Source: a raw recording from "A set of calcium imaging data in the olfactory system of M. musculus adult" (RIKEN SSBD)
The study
The authors use in vivo two-photon GCaMP imaging in adult mice, at several stages from sensory neurons in the nose to mitral/tufted cells in the olfactory bulb, to compare activity during nasal airflow and during odors at several dilutions.

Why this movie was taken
It is one of many repeated recordings at different airflow rates (50, 100, 200 and 300 among those listed); this is field anterior3, rate 200 (probably mL/min), trial 3. It shows the olfactory bulb, where axon terminals of olfactory sensory neurons (OSNs) in glomeruli carry GCaMP (variant not recorded), brighter when calcium rises. Both panels show the same 509 x 509 µm field, 1.99 µm per pixel. Left: fluorescence in gray, lightly smoothed. Right: change relative to the mean of 0-9 s, blurred by 4 µm: black none, red +12%, yellow +32%, white +60% or more, blue -10%, cyan -20%. There are 104 frames, 0.429 s apart, each a 3-frame running mean, from 0.0 to 44.2 s of a 45 s recording. Stimulus times are not recorded; onset near 13 s is only inferred from sampled trials of the series, and the end is unknown. Motion and bleaching are uncorrected. Single sniffs cannot be resolved, and fast flicker or banding may be aliasing. The recording was not chosen for its content and may be uneventful.

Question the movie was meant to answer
Does calcium in OSN terminals change with nasal airflow at this rate, and if so, where, when and in which direction?

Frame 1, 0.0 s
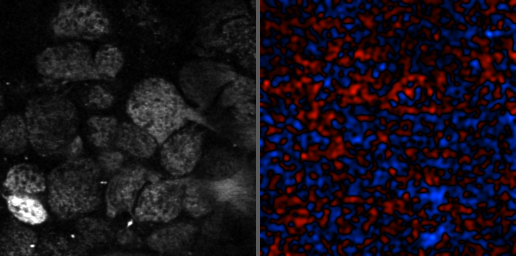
Axon terminals of olfactory sensory neurons fill the glomeruli of this dorsal-type bulb surface, seen as rounded, finely mottled territories mostly about 60-120 µm across. From other work, each glomerulus collects axons from neurons expressing one odorant receptor, so each is a separate input channel to mitral and tufted cells. The dark gaps between them probably hold unlabelled juxtaglomerular cells and vessels, and the tapering, streaked extension of one pear-shaped glomerulus is probably its incoming axon bundle.

Spikes arriving from the nose open presynaptic calcium channels, which raises GCaMP fluorescence and drives glutamate release. Airflow could raise calcium because many of these neurons are mechanosensitive, or because air carries trace odorants; less input or GABA- and dopamine-mediated presynaptic inhibition could lower it. The trial asks which glomeruli respond, and in which direction.

The terminals now appear to be at rest under ongoing breathing. Changes from baseline form mostly fine speckle that ignores glomerular outlines, as noise would; two small below-baseline patches near the lower glomeruli may be slight resting fluctuations. One glomerulus is far brighter than its neighbours, but resting brightness also depends on GCaMP expression and axon density, so it need not mean greater activity.

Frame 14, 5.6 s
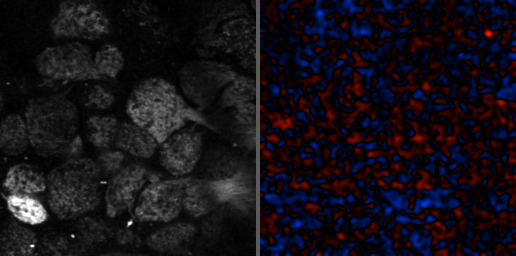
The sensory terminals stay at rest, with no glomerulus moving steadily away from its baseline calcium. Weak rises and dips of about 10% come and go within a second or so and seldom follow a glomerular outline, and each glomerulus keeps its relative brightness. The low patches I noted near the lower glomeruli at 0.0 s did not persist, so they were probably noise. The shallow dip now crossing several lower glomeruli is a horizontal band, which fits aliased breathing or slight motion better than inhibition of one receptor channel.

Steady fluorescence suggests that calcium entering with ongoing spikes is balanced by extrusion and buffering, though sniff-by-sniff transients could be hidden. One spot about 10 µm wide, in the dim tissue beside the upper glomeruli, goes from below to above baseline. It is far smaller than a glomerulus, so a small structure shifting in or out of focus is likelier than an airflow response.

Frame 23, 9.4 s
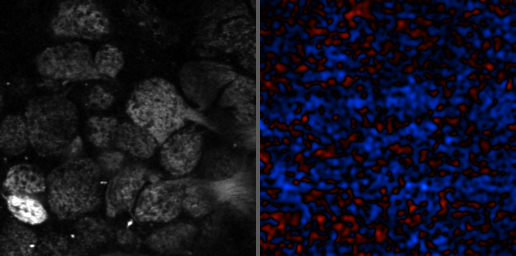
The sensory terminals still show no sustained response in any one glomerulus. Between 6 and 8.6 s, weak rises and dips of about 10% keep moving between different groups of glomeruli. By 9.4 s a shallow dip covers much of the middle of the field, while patches near the top and among the lower-left glomeruli stay slightly above baseline.

The dip crosses several receptor channels and the dim tissue between them in horizontal bands, and it does not pick out glomerular outlines. Inhibition of one channel is therefore unlikely. Aliased breathing rhythm or slight brain motion probably contributes, and a brief shared fall in sensory input or early bleaching is also possible. Only persistence would make this a real calcium decrease, and it comes before the inferred airflow onset.

The small spot beside the upper glomeruli fades, weakly returns near 8.2-8.6 s, then fades again, which still fits a structure drifting through focus.

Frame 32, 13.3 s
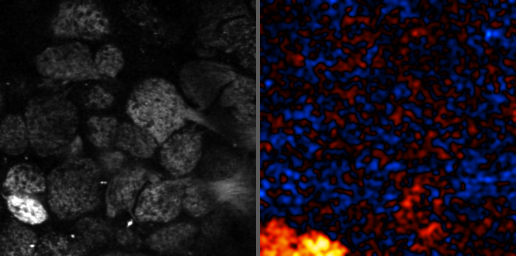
Sensory terminals in two neighbouring glomeruli at the lower-left edge, just below the brightest one, abruptly gain calcium. They were near baseline at 12.9 s, and by 13.3 s one has risen about 15-20% and its neighbour about 30-40%. Unlike the earlier flicker, this rise is strong and confined to glomerular territory. It probably reflects a burst of spikes in two receptor populations, opening presynaptic calcium channels and promoting glutamate release.

The timing matches the inferred airflow onset, but mechanical stimulation and trace odorants remain equally possible causes. The adjacent bright glomerulus stays near baseline, so resting brightness does not predict responsiveness. Two lower-centre glomeruli show only weak, patchy rises, partly present before 12.9 s. Because these are the field's last-scanned lines if scanning runs downward, other channels may merely appear later.

The broad dip at 9.4 s was gone by 10.3 s, arguing against sustained inhibition or bleaching.

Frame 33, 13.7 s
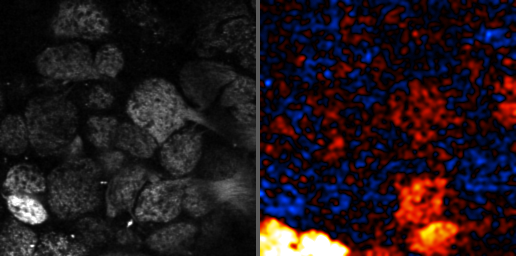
Sensory input now engages more receptor channels at graded strengths. Terminals in the two lower-left glomeruli climb to about 60% above baseline over most of their area, where the scale tops out. The two lower-centre glomeruli now rise within their outlines, the upper averaging about 12% and the lower about 16-20%, so their patchy signal at 13.3 s was probably partly the start of this response. The lower one shares scan lines with the lower-left pair yet rises less, so scan order cannot explain that difference.

A glomerulus at the right edge gains roughly 5-8%, the small wedge-shaped territory left of centre about 7%, and the large pear-shaped one about 4%, all still tentative. Continued spiking probably brings calcium in faster than terminals clear it, though frame averaging blurs the true speed. Such selectivity could reflect receptor-dependent airflow sensitivity or trace odorants.

The brightest glomerulus slips to about 5% below baseline, which could be the start of an opposite response but is still within reach of slight movement. The weak dip around the right-hand axon bundle was already present at 13.3 s, so it is not clear inhibition.

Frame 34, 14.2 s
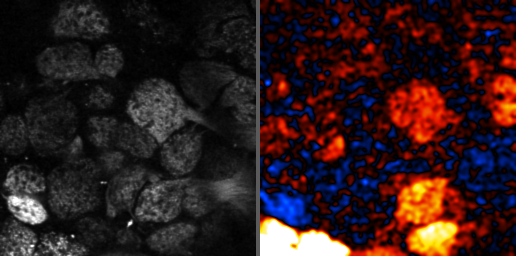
Sensory input keeps building across several receptor channels, now with a possible opposite response in one. Calcium in the large pear-shaped glomerulus rises to about 10-15% above baseline and fills its outline, confirming the tentative gain at 13.7 s. The right-edge glomerulus reaches roughly 14-18%, the two lower-centre ones average about 22% and 32-37%, and the small wedge-shaped territory about 15%. The lower-left pair stays off the scale, but its raw fluorescence is still climbing steeply. The round glomerulus between the pear-shaped and lower-centre responders remains near baseline, so brain motion or a field-wide shift is an unlikely cause.

Terminals in the brightest glomerulus sink to about 10% below baseline, largely within its outline. Reduced firing in the nose could do this. Presynaptic inhibition is another candidate, but GABA-B inhibition of these terminals is reported to act largely within a glomerulus (PMC7335155), so active neighbours are not an obvious source. A slight focus shift is possible and persistence is needed. The weak dip near the right-hand axon bundle continues mainly in dim tissue, so its meaning stays unclear.

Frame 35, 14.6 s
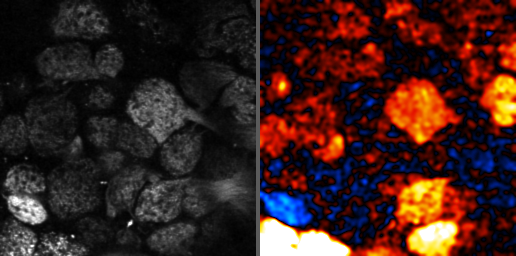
Sensory input is still building, and the receptor channels follow different time courses. In the right-edge glomerulus, terminal calcium climbs from about 20-25% to 30-40% above baseline, while the pear-shaped glomerulus reaches about 20%. The lower of the lower-centre pair passes 50% in places, but the upper gains little and may be nearing a plateau. These differences probably reflect how quickly each neuron population is recruited and how much calcium builds up with each burst.

The pear-shaped glomerulus's rise fades at the neck of its axon bundle, as expected if calcium enters mainly at presynaptic terminals.

Terminals in the brightest glomerulus fall to about 12-14% below baseline, now throughout the outline, while the glomerulus just above stays near baseline. This persistence favours reduced spiking or presynaptic inhibition over focus drift, without separating them.

Left-side and upper glomeruli show weaker, patchy rises near 10%, still tentative. A small patch in dim left-side tissue brightens too, perhaps a minor glomerulus.

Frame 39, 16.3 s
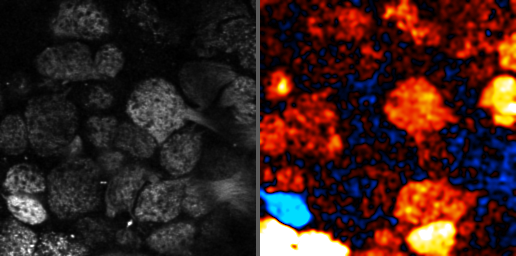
Sensory input is shifting from shared recruitment to diverging courses: some receptor channels hold, others decline and one is increasingly suppressed. Terminal calcium in the right-edge glomerulus edges up to about 35-45% above baseline and the pear-shaped one eases to 15-20%, while the upper lower-centre glomerulus slips from about 25% to 17%, and the wedge-shaped territory weakens from about 24% to 16%. The lower-left pair is still off the scale, yet its raw fluorescence peaked at 14.6-15.0 s and has already dropped by about a tenth, so the strongest inputs are fading too. Receptor-neuron adaptation or presynaptic inhibition could produce these early declines, if calcium clearance now outpaces entry.

The large left glomerulus and its edge neighbour now fill their outlines at about 8% and 12%, confirming their tentative rises. The small left-side patch also persists, its core near 45%, supporting a minor glomerulus. The elongated upper glomeruli fade toward baseline.

Terminals in the brightest glomerulus fall steadily to about 20% below baseline, while the glomerulus just above rises slightly. This gradual, outlined fall suggests loss of ongoing calcium entry, through presynaptic inhibition or reduced firing in the nose.

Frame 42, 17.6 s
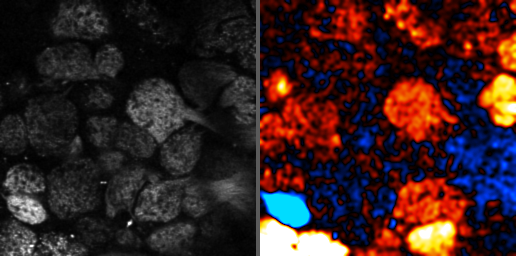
Sensory input is now separating into sustained and fading channels. Terminals in the right-edge glomerulus and the lower of the lower-centre pair hold near 40% above baseline, so calcium entry there still roughly matches clearance. The upper lower-centre glomerulus slips further, from about 17% to 13%, and the pear-shaped one eases slightly. Because neighbours diverge under the same airflow, adaptation or presynaptic inhibition probably acts with channel-specific strength.

Terminals in the brightest glomerulus pass 20% below baseline almost uniformly, where the scale ends; their raw fluorescence shows the fall continuing, to nearly 30%. The sustained loss strengthens the case for reduced ongoing calcium entry.

The dip around the right-hand axon bundle deepens to about 5-6% on average, with patches near 10%, and spreads through dim tissue up between the pear-shaped and right-edge glomeruli. It is now more than flicker, but follows no glomerular outline. Lower axonal calcium is possible; slow focus drift or light absorption by dilating vessels could also explain it.

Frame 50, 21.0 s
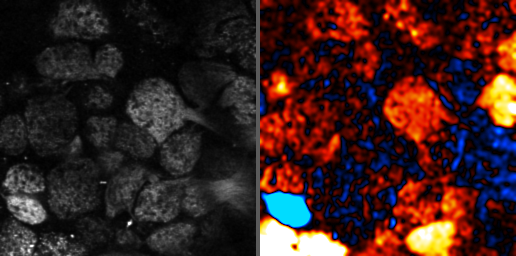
Sensory input has settled into a channel-specific plateau. Terminals in the right-edge glomerulus and the lower of the lower-centre pair hold near 40% above baseline, and the pear-shaped one stays near 15%, so its slight easing at 17.6 s did not continue. The small left-side patch keeps about 30%, with a core above 40%, so it also sustains its input. The large left glomerulus becomes patchy at about 5%, consistent with adaptation or presynaptic inhibition.

The upper lower-centre glomerulus also fades to about 10%, while its small right-hand neighbour holds near 15% and so now stands out. The neighbour was already raised by 14.2-15.4 s, when I read the two as a single response; their divergence suggests two receptor channels, the smaller slower to build and less prone to fade.

Terminals in the brightest glomerulus remain beyond the lower scale limit, and their raw fluorescence keeps creeping down to about 35% below baseline, consistent with sustained, slowly deepening suppression. The round central glomerulus gains a thin dip along its right edge and a weak rise along its left, which fits a sideways tissue shift of about 0.6 µm. The dip around the axon bundle eases from 5-6% to about 3%, so it was transient, and movement may contribute there too.

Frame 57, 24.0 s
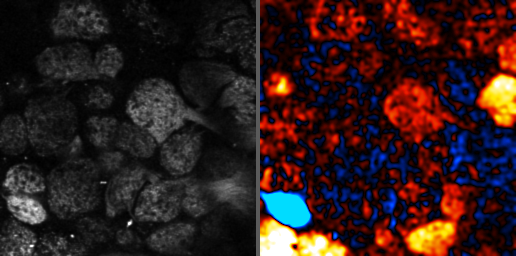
Sensory input begins to weaken across the recruited receptor channels, but the airflow response has not ended. In the right-hand glomerulus of the lower-left pair, terminal calcium starts to drop by 23.6 s and falls to about 40-50% above baseline by 24.0 s, while its neighbour stays mostly off scale. The lower glomerulus of the lower-centre pair eases from about 40% to 25%, and the upper one breaks into weak patches. Its small neighbour peaks near 20-23% around 22.7 s, then slips to about 12%; this separate course supports two receptor channels.

These declines probably mean calcium clearance now exceeds entry. The last step, which also takes the pear-shaped glomerulus to about 9%, is shared by many glomeruli within half a second, so weakening airflow or breathing rhythm is likelier than adaptation or presynaptic inhibition in each channel separately; only persistence will tell.

The brightest glomerulus stays below the lower scale limit. Its raw fluorescence has levelled off at its lowest, about 35-37% below baseline, so the slow suppression has stopped deepening just as the activated channels start to fade.

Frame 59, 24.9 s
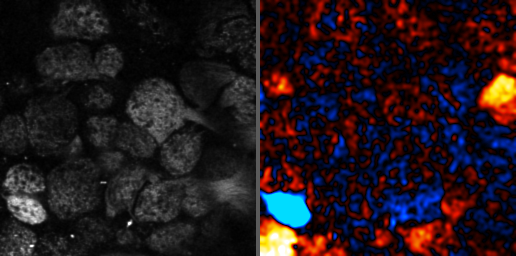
Sensory input now drops quickly and almost together across the activated receptor channels, so the shared step at 24.0 s was the start of a real decline. Within 0.9 s, terminal calcium falls from about 45% to 11% above baseline in the right-hand glomerulus of the lower-left pair, and from 25% to about 9% in the lower of the lower-centre pair. The pear-shaped glomerulus returns nearly to baseline. This synchrony fits airflow ending or weakening, with terminals clearing calcium as spiking drops, better than channel-specific adaptation. Recovery is uneven: the left member of the lower-left pair stays highest, and the right-edge territory splits, its lower part falling to about 10% while its upper part keeps 30-35%.

The upper lower-centre glomerulus undershoots to about 5% below baseline, largely within its outline while its small neighbour stays above. Lingering presynaptic inhibition or a post-response fall in firing could explain this, if it persists.

Terminals in the brightest glomerulus remain beyond the lower scale limit, but their raw fluorescence has turned upward, from about 35% to 32% below baseline. The suppression therefore begins to lift as the activated channels fall, which fits both depending on the same drive.

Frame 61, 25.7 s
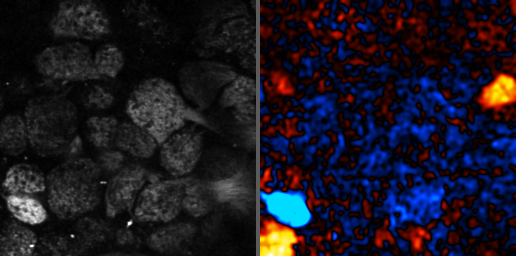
Most recruited channels are now close to rest, with only two still clearly active, which strengthens the case that the airflow drive has ended or weakened. Terminal calcium in the right-hand glomerulus of the lower-left pair is near baseline. The lower of the lower-centre pair retains only weak patches, and its small neighbour nearly recovers. The left member of the lower-left pair eases to about 35%, so continued firing or slow calcium clearance probably prolongs its signal.

The split in the right-edge territory is now sharp: its upper part holds 25-30%, while its lower part falls almost to baseline. This could mark two adjoining receptor channels or uneven input within one.

The upper lower-centre glomerulus now undershoots more uniformly, near 7%, favouring lingering inhibition or reduced firing. A weaker dip also covers the pear-shaped and central glomeruli plus dim tissue; like that at 9.4 s, it may be breathing-related or motion. The brightest glomerulus still looks fully suppressed at the display limit, but its raw fluorescence keeps rising, to about 26% below baseline, so its ongoing calcium entry is returning gradually.

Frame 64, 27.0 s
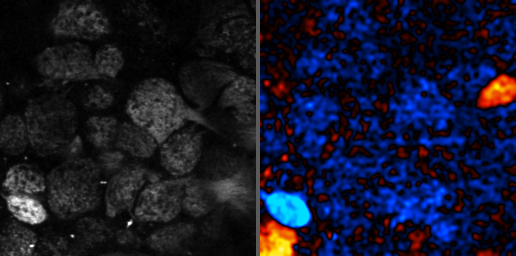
The activated channels keep draining calcium, and a post-response undershoot now appears in several others. The left member of the lower-left pair eases from about 35% to 26% above baseline, and the upper right-edge responder slips from about 28% to 20%. This slower tail fits weakening residual firing or prolonged calcium clearance. The right-edge signal keeps a sharp lower border, modestly favouring two adjoining receptor channels.

The upper lower-centre glomerulus stays near 7% below baseline, supporting lingering presynaptic inhibition or reduced firing. The dip I called possible breathing or motion at 25.7 s persists in the pear-shaped and large left glomeruli, both earlier responders, at about 4-5%, against 2-3% in the round central one. That favours a small real undershoot there, although similar 2-3% dips in dim tissue and toward the top suggest some field-wide drift or bleaching.

The brightest glomerulus is now about 20% below baseline and back at the edge of the scale, so its mottling and retreat at the rim belong to a recovery already well under way; roughly two-fifths of its suppression has lifted.

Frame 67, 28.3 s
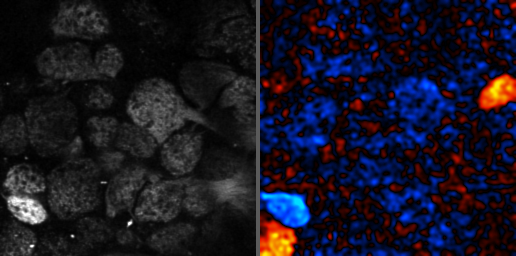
The suppressed channel continues its slow recovery. Terminals in the brightest glomerulus rise from about 20% to roughly 13-16% below baseline, so just over half of their lost signal has returned. Their left end looks slightly lower than the middle, so calcium entry may be returning unevenly, although a slight focus shift could add to that difference. Recovery that starts with the shared decline but takes about 4 s to reach halfway is slower than the fall in most activated terminals. This fits presynaptic inhibition wearing off slowly, or the gradual return of firing in the nose.

The upper lower-centre glomerulus loses about half of its undershoot, leaving only weak patches. The pear-shaped glomerulus stays about 4% below baseline, while dips in the surrounding dim tissue recede. This favours a real undershoot in its terminals and weakens field-wide bleaching as the explanation.

The two remaining active channels barely change: the left member of the lower-left pair holds near 22% and the upper right-edge responder stays near 20% or edges up. The second does not look like slow calcium clearance alone, so residual firing is likelier there.

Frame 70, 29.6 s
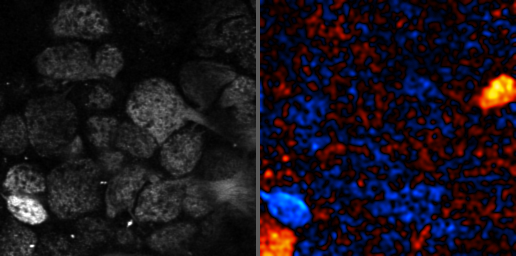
Most channels continue back toward resting calcium, while the two that are still active now diverge. The left member of the lower-left pair eases to about 18% above baseline, whereas the upper right-edge responder climbs again, from about 20% at 27.0 s to 25-29%, with its core above 30%. Calcium clearance alone should only let that signal fall, so renewed or continuing spike input is likelier there, although local focus drift is not excluded.

Terminals in the brightest glomerulus recover gradually to about 11% below baseline, and the left end now catches up. This fits slow relief of presynaptic inhibition or returning firing in the nose.

The pear-shaped glomerulus loses most of its undershoot, keeping only a weak dip in its upper right part, while the large left glomerulus remains patchily low. The upper lower-centre glomerulus is still about 4% below baseline, little changed from 28.3 s, so its undershoot is fading slowly; breathing-related fluctuation may contribute, since the dip spreads slightly past its outline.

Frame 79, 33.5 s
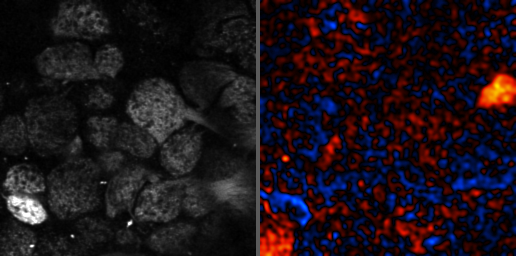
The suppressed channel is close to resting calcium, and late activity is now confined mainly to the upper right-edge glomerulus. Terminals in the brightest glomerulus climb gradually from about 11% below baseline until much of its interior is near rest by 33.5 s, with a weaker dip of roughly 5-10% left along its upper and right rim. Gradual relief of presynaptic inhibition or returning firing fits the interior; the rim could be terminals that recover later, but slight sideways drift of so bright a structure would also leave such an edge.

The left member of the lower-left pair eases to about 11% above baseline, while the right-edge responder declines slowly from 25-29% to about 20%. So shallow a decline favours continuing spike input over slow clearance, though focus drift could add to it. The lower of the lower-centre pair keeps weak patches, and the upper one loses most of its dip by 33.5 s.

The small wedge-shaped territory stays weakly raised, averaging about 5% with a brighter streak, from about 30.9 s, perhaps renewed weak input or local movement.

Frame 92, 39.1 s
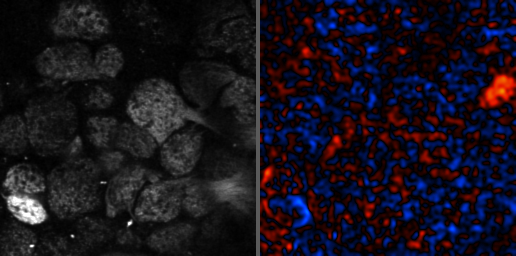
The last active channels are winding down slowly, and the field is nearing resting calcium. Terminals in the right-edge glomerulus ease from about 20% to 11-14% above baseline, still within a sharply bounded territory. The left member of the lower-left pair fades from about 11% to about 3%, with only scattered patches left. Several seconds of such shallow decline suggest that residual spiking is tapering in the right-edge channel, since terminals in other glomeruli lost most of their signal within a second or two. Lingering odorant, slowly adapting receptors or some focus drift could sustain it.

Much of the brightest glomerulus's interior stays near rest, so its suppression has largely lifted. A dip remains along its right rim, varying in width, while the left edge of the glomerulus above brightens at times. These opposite edges favour slight sideways drift over late-recovering terminals.

The wedge-shaped territory stays weakly raised, partly fading by 39.1 s. Shallow dips on the right keep changing and follow no outline, so they are probably not inhibition.

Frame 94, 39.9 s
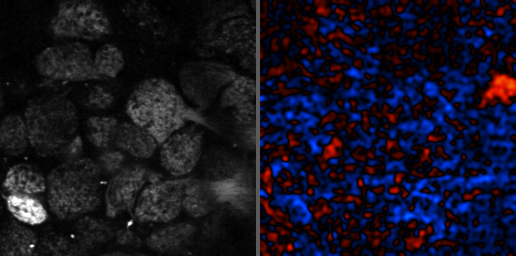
Most sensory terminals stay near resting calcium, with no new channel-specific response. The right-edge glomerulus still holds about 10-12% above baseline while a shallow dip builds over 0.9 s across the middle and right of the field, averaging only 2-4% over glomeruli with patches near 10%. Its signal therefore has not vanished with that background, which fits continuing weak spike input, though local focus drift remains possible.

The dip crosses the lower-centre glomeruli, the right-hand axon bundle and dim tissue in uneven horizontal bands, much like the one at 9.4 s. Because that earlier dip came before the inferred airflow onset, this one is probably aliased breathing or slight motion, perhaps over mild bleaching, and not renewed presynaptic inhibition.

The wedge-shaped territory keeps a compact weak rise, averaging 6-7%, so its fading at 39.1 s did not continue. The brightest glomerulus's rim dip strengthens at 39.5 s and then weakens; such quick variation favours movement over slow terminal recovery.

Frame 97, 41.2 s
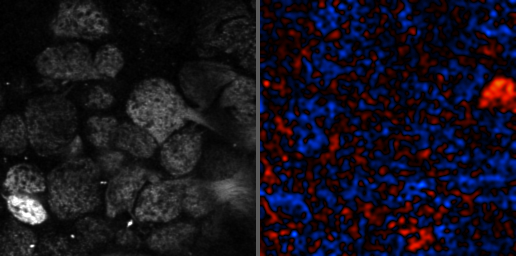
The right-edge channel stays weakly active while the rest of the field remains near resting calcium. Its terminals hold about 10-13% above baseline within their sharply bounded territory as the surrounding dip lifts. That independence still favours low-level spike input, although local focus drift is not excluded.

The broad dip across the middle and right breaks up by 41.2 s, leaving thin bands over the upper lower-centre glomerulus and the axon bundle. Such quick reversal across several channels and dim tissue supports aliased breathing or slight motion over presynaptic inhibition, and bleaching alone would not reverse.

In the lower of the lower-centre pair, an earlier responder, a patch near its left side grows slightly to about 12-15%. It does not fill the outline, so residual input and movement are both possible. The wedge-shaped territory fades to a thin streak, and the brightest glomerulus keeps its dip mainly along the upper rim, consistent with small shifts of the tissue.

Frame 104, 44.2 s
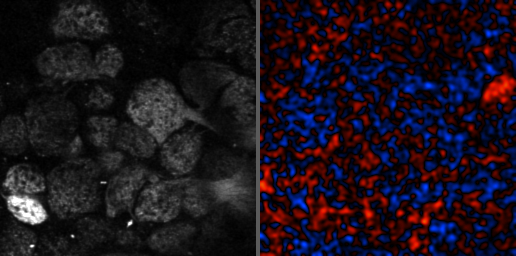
The recording ends with nearly all sensory terminals near resting calcium, while the right-edge channel remains weakly active. Its terminals ease only slightly, to about 10% above baseline, so any return to rest falls outside the movie. Low-level spiking, perhaps from lingering odorant or slowly adapting receptors, still fits; its upper-left border recedes slightly, so tissue drift may shape the signal too.

The brightest glomerulus shows a thin rise along its lower-left edge from about 42.1 to 43.8 s, opposite a dip along its upper right. These opposed edges within one glomerulus strengthen the case for sideways drift and fit suppression that has largely lifted. The patch in the lower of the lower-centre pair fragments without filling the outline, so it was probably not renewed input.

Overall, the trial shows graded, channel-specific increases and one sustained, reversible decrease that began together and started to reverse together. The timing suggests airflow drove both, but cannot separate mechanical from odorant input, or presynaptic inhibition from reduced firing.

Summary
Olfactory sensory neurons send spikes from the nose to glomeruli, where calcium entering their terminals drives glutamate release. Each glomerulus pools axons from neurons expressing one receptor (known from other work), so the field shows many input channels side by side.

Until 12.9 s terminals stayed at rest, with only shifting noise and banded fluctuations. At 13.3 s the lower-left pair abruptly gained calcium, reaching about 60% above baseline by 13.7 s and peaking off scale at 14.6-15.0 s. The lower-centre, pear-shaped, right-edge and several weaker glomeruli followed. Some channels then held a plateau, while the upper lower-centre glomerulus faded and its small neighbour, raised by about 15 s, held. The brightest glomerulus went the other way, falling slowly from 13.7 s to about 37% below baseline at 22-23 s.

Most activated terminals lost their calcium signal together between 23.6 and 25.7 s, probably because drive ended or weakened. The brightest glomerulus began to recover with them, from about 24.5 s, but slowly, reaching halfway near 28 s. The upper right-edge territory remained about 10% above baseline at 44.2 s.

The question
The movie answers this largely. Terminal calcium changes clearly, in both directions, and in selected glomeruli. Frames at 13.3-15.0 s show the increases, 13.7-23 s the decrease, 23.6-25.7 s the shared decline, and 24.5-33.5 s recovery from suppression. The outlined, opposite responses of neighbouring glomeruli make motion or bleaching an unlikely main cause; the tissue shifted sideways by less than 1 µm.

The link to airflow is still inferred, because stimulus times are not recorded. Five other trials of this field, at rates 50 to 300, repeat the onset and the turn near 24 s, and the sustained part of most increases is larger at higher rates, which supports it. The trial cannot separate mechanical drive from trace odorants, or presynaptic inhibition from reduced firing. The coloured scale clips the extremes, so their course comes from the raw fluorescence, and changes of a few percent remain uncertain.

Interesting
1. The glomerulus brightest at rest was suppressed beside the strongest responders, and recovered more slowly than most of them fell. It may have high ongoing input that airflow reduces. The decrease is fairly certain, its cause is not. Inhibition from the neighbours looks less likely: in a rate-50 trial suppression persisted after most of their increase had faded, and GABA-B inhibition of these terminals is reported to be largely intraglomerular (PMC7335155). Blocking GABA-B and D2 receptors locally while repeating the airflow would test presynaptic inhibition; recording its sensory neurons would test reduced firing.

2. The upper right-edge territory stayed active about 20 s after the shared decline and rebounded between 27.0 and 29.6 s, while its lower part fell quickly across a sharp border. This could mean two receptor channels, one with lingering spikes. I am moderately confident, since the tail recurs in the other trials, but drift could contribute. Longer, motion-corrected trials with receptor-tagged axons would help.

3. Under the same airflow, the upper lower-centre glomerulus faded and undershot, its small neighbour built more slowly, and the lower one held. Channels may differ in adaptation or inhibition. I am moderately confident: in trials at 50 and 100 the upper one dipped below baseline within a few seconds of onset, as if a slow suppression were hidden under its rise. Odour-filtered air and faster imaging would test this.

